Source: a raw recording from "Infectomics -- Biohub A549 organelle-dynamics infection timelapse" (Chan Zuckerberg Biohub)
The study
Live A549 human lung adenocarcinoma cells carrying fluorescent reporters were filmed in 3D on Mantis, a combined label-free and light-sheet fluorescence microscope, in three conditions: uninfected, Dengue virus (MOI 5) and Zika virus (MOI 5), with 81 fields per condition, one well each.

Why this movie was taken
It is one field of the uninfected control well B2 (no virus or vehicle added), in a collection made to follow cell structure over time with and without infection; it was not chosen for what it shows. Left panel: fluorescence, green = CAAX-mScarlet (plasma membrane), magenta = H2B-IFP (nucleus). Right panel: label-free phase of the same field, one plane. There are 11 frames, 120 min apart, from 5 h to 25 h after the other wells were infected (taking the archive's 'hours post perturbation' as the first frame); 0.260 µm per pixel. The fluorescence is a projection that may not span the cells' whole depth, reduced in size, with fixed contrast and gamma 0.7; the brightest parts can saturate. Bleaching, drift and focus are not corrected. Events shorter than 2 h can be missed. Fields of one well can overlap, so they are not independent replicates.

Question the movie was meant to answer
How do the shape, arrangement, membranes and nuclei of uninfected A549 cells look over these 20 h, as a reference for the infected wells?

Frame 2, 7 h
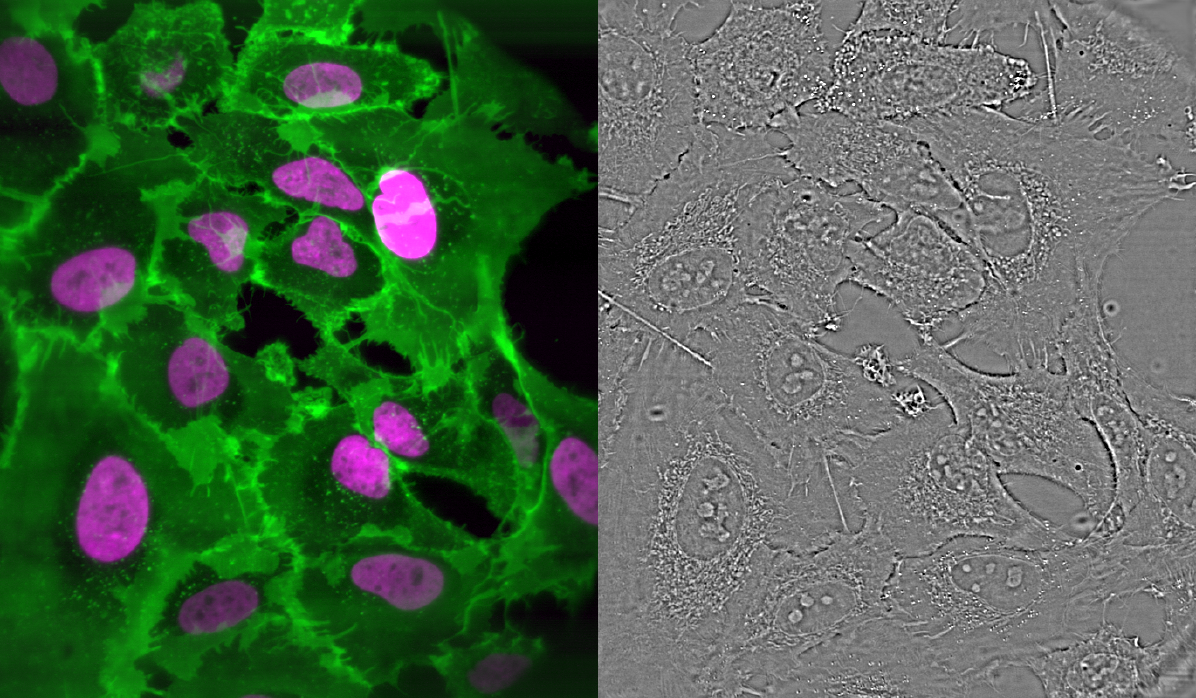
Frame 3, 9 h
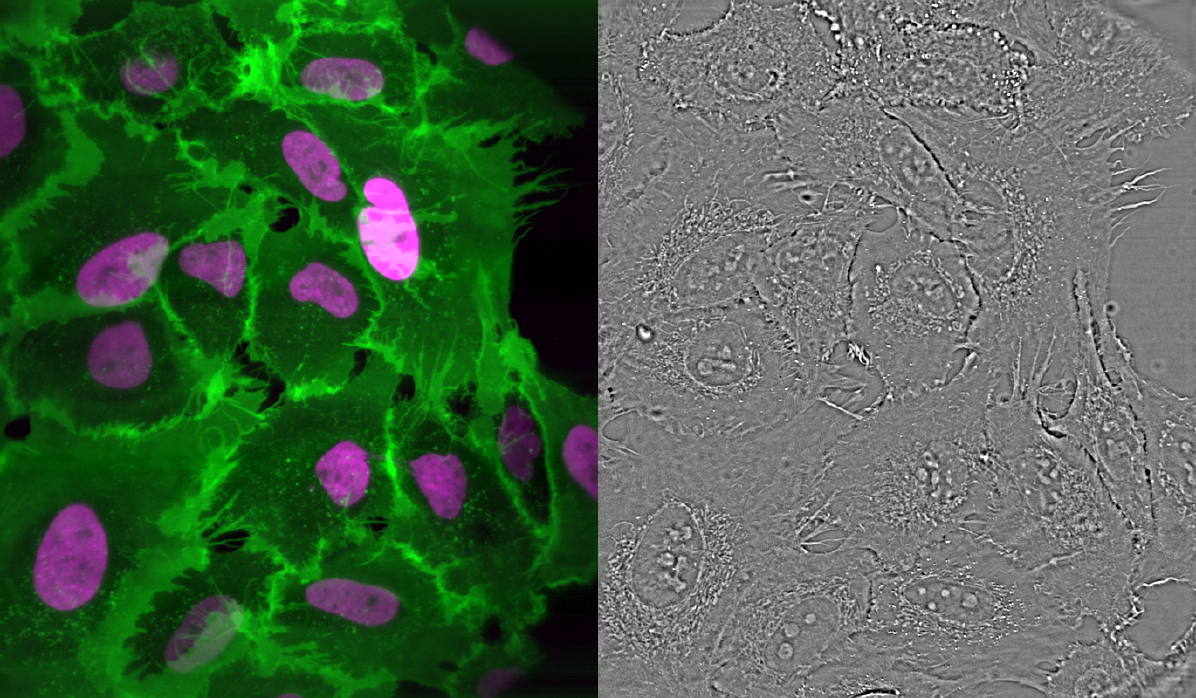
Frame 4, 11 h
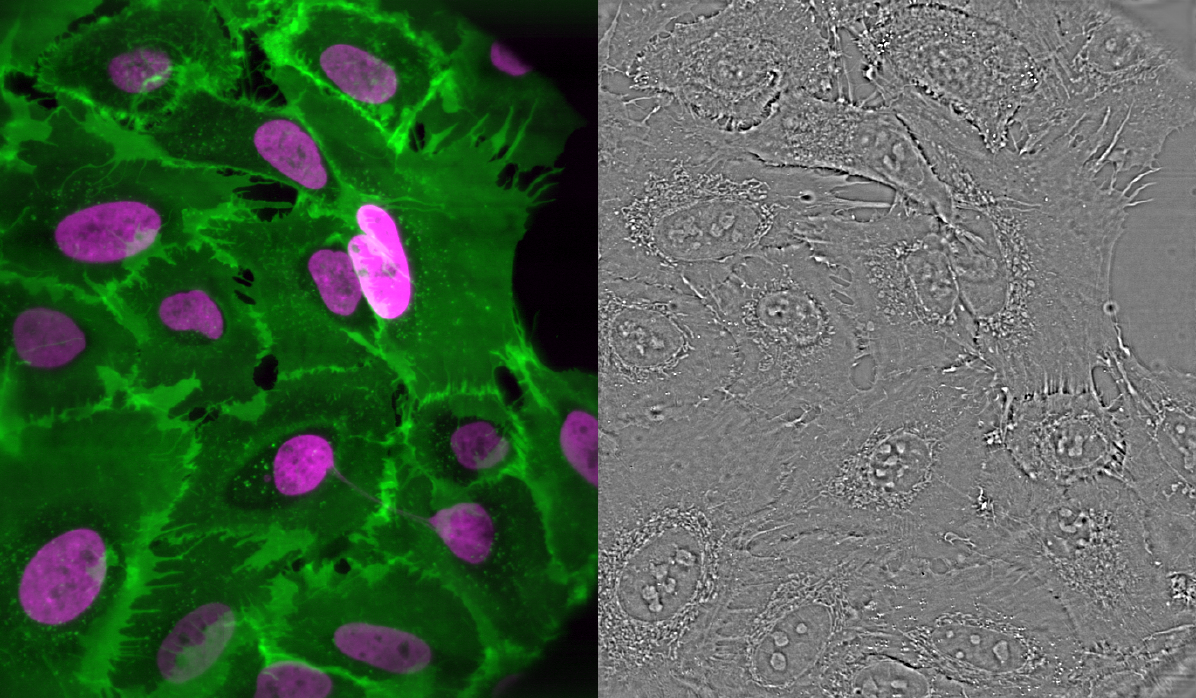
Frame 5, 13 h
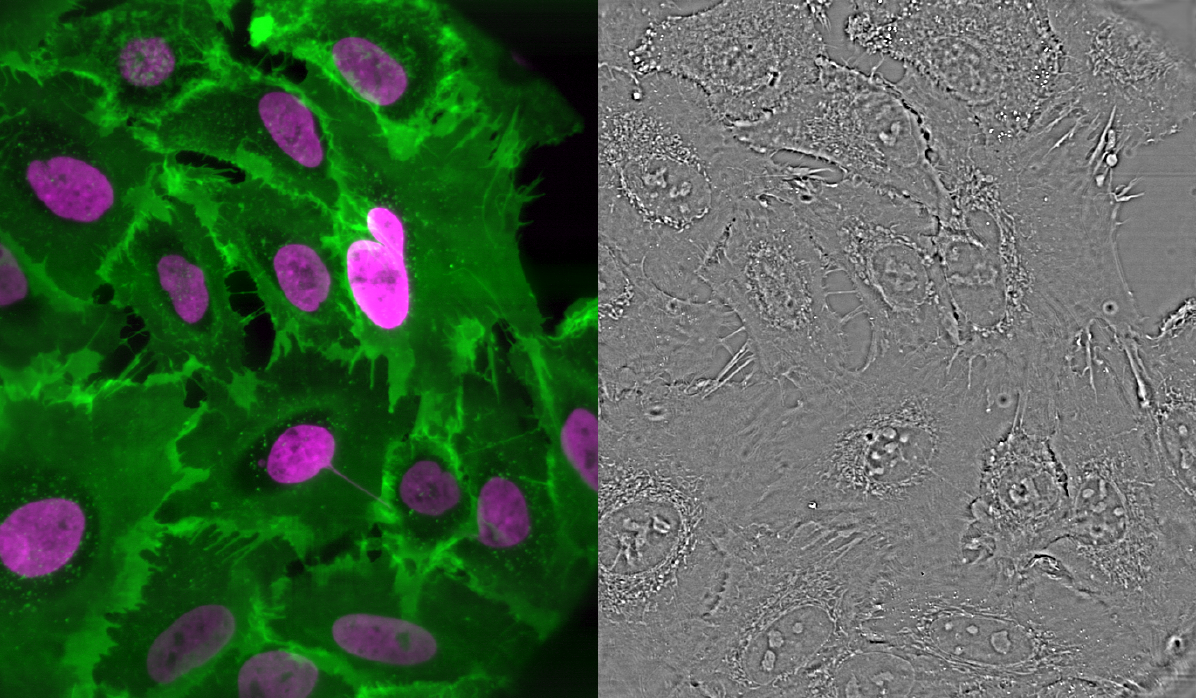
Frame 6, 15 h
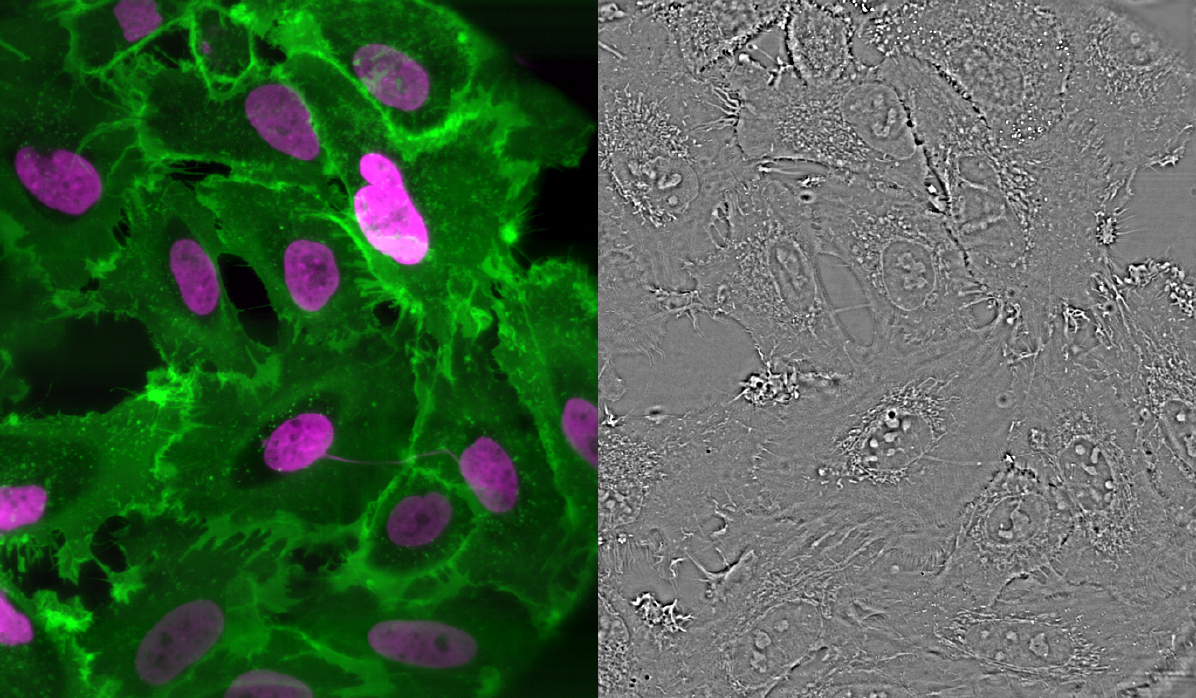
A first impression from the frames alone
Sisters joined by chromatin for about 10 h or more apparently go back to being one binucleate cell. Seen: one nucleus becomes two by 7 h. Fine H2B strands link them at 9 h, and a clear thread crosses a CAAX-rich border through 19 h. At 21 h the nuclei lie about 24 µm apart instead of about 50 µm, the border between them is gone and granular organelles surround both. By 23-25 h the nuclei press together. Known: chromatin in the intercellular bridge can delay abscission, and the furrow can then regress. Inference: these cells spread, took up separate territories and had an intervening neighbour, yet probably never finished cytokinesis. Such a late merger could produce tetraploid cells that look like products of virus-induced fusion.

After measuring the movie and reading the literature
Sister cells joined by chromatin merge back together
In one of three sister pairs seen joined by a DNA-containing thread, two uninfected lung cancer cells that had lived side by side about 50 micrometres apart became, 12 to 16 hours after dividing, what looks like one cell with two touching nuclei.

Cytoplasmic continuity, midbody state and DNA content could not be tested: there is no dye, midbody marker or z-stack. Of three sister pairs seen with a long H2B thread, one merged and two did not.

A bright round nucleus at 5 h has become two by 7 h, so anaphase fell in that interval. The daughters moved 45 µm apart by 11 h and stayed at 45 to 54 µm until 19 h, each in its own spread territory with a CAAX-rich border between. H2B strands joined them at 9 and 11 h, and one continuous thread at 15, 17 and 19 h. At 13 h the thread is not visible beside a neighbour. That neighbour's nucleus passed from 21.7 µm above the line to 14.9 µm below it between 11 and 15 h, after which the thread is whole again.

Between 19 and 21 h the nuclei came from 52 to 23 µm apart and the thread became a short thick stalk. The weakest CAAX barrier on any route between them, 0.18 to 0.30 at 9 to 19 h, fell to 0.07 in 3 of 3 later frames, while the outer border stayed at 0.21 to 0.24. The two unmerged pairs kept their barrier in 12 of 12 measured frames. One field of thread-like organelles and CAAX puncta surrounds both nuclei, and by 23 to 25 h they touch. Bleaching or splicing would not do this: the outer border persists, and an overlapping field shows the left half. Projection could hide a thin septum or stacked cells, though stacking should raise the membrane signal. The barrier was already weak at 19 h, and nearness to the CAAX-dark nuclear zone may explain part of the fall.

The best reading is that abscission was not completed and the partition regressed 12 to 16 h after anaphase, leaving a binucleate cell. The chromatin thread is the likely reason, but cause is inferred, and a thread is not sufficient. Equalising H2B brightness is no proof, since the field edge dims nuclei to about 0.6.

The record has no paper. The nearest opened study followed bleomycin-treated mammary cells whose bridges broke, persisted to 21.3 h, or ended in binucleation at 4.6 to 12 h. Chrysotile-treated cells rejoined after 7 h. What is left as new is one case without added damage in A549 cells, slightly later, between well-spread sisters with a visible border, after a neighbour crossed the line. For the infection study it is a caution: a binucleate cell need not be a virus-made fusion.

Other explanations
1. One sister slid over or under the other without merging: about 0.08. For: projected image, crowded cells, weak border already at 19 h. Against: stacked membranes should add CAAX signal, but no route between the nuclei needs more than 0.074, and organelles fill the space between both nuclei in one phase plane. Would be settled by the z-stack.
2. Abscission finished and separate sisters later fused by true membrane fusion: about 0.08. For: a border crossed the thread for 10 h, and the thread was not seen whole at 13 h. Against: the thread is continuous at 15, 17 and 19 h and becomes the stalk at 21 h, which suggests a tube still joined them.
3. Unrelated cells: about 0.01. Against: thread and nuclear shapes can be followed; 2 h gaps, but no swap candidate seen.
4. Artefact (splice, drift, focus, bleaching, colour bleed): about 0.02. Against: overlapping field shows the left half, phase shows the thread, and the outer border stays bright in the same frames.
5. Virus-induced fusion: excluded as far as the record goes, since this is the uninfected well.

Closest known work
Nearest: PMC3343085 (opened): H2B-GFP human mammary epithelial cells with bleomycin-induced bridges; of 14 tracked, 5 broke the bridge and divided, 3 became binucleate 4.6 to 12.0 h after anaphase by furrow regression, 4 stayed joined by a nuclear string, some still at 21.3 h. Same: H2B thread, mixed fates, very late binucleation. Left as new here: no added damage, A549 cells, a membrane marker showing the border between well-spread sisters before it was lost, 12 to 16 h (just beyond their range), and a neighbour that crossed the line.
PMC4891019 (opened): after chrysotile, an RPE-1 pair spent 7 h in cytokinesis, then approached and fused into one binucleate cell; also shown in LC-HK2. Same outcome; the obstacle is a fibre.
PMC5432067 (opened): cites re-fusion of tethered Hodgkin sister cells after incomplete cytokinesis (Rengstl 2013, PMC3870723, could not be opened). No chromatin thread in the passages read.
PMC3411112 (opened): commentary; chromosome bridges can delay abscission or end in tetraploidy.
PMC12217976 (abstract only): persistent DNA bridges keep the checkpoint active; BLM-deficient cells abandon cytokinesis.
PMC12528419 (abstract only): nuclei joined by chromatin bridges are under tension.

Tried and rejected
H2B equalisation between the nuclei (right/left mean ratio 0.53 at 13 h to 0.91 at 25 h) as proof of mixing: rejected, because the field edge alone dims the same nucleus to 0.55-0.70.
Automatic ridge tracing of the comparator threads is weak: in 7 of 10 measured frames at least one null path scored as high as or higher than the thread (all 5 Zika frames and 2 of 5 in the second uninfected pair), although thread medians always exceeded null medians; segmentation failed in Zika frames 8 to 10. Comparator threads therefore rest on eye tracing.
The bright phase debris near the border is not treated as a midbody: it moved right while the nucleus moved left.
Integrated H2B after mitosis does not sum exactly (181 to 196) and falls later; it is not used as DNA content.
Virus-versus-control comparison of bridge frequency: not attempted, too few fields.

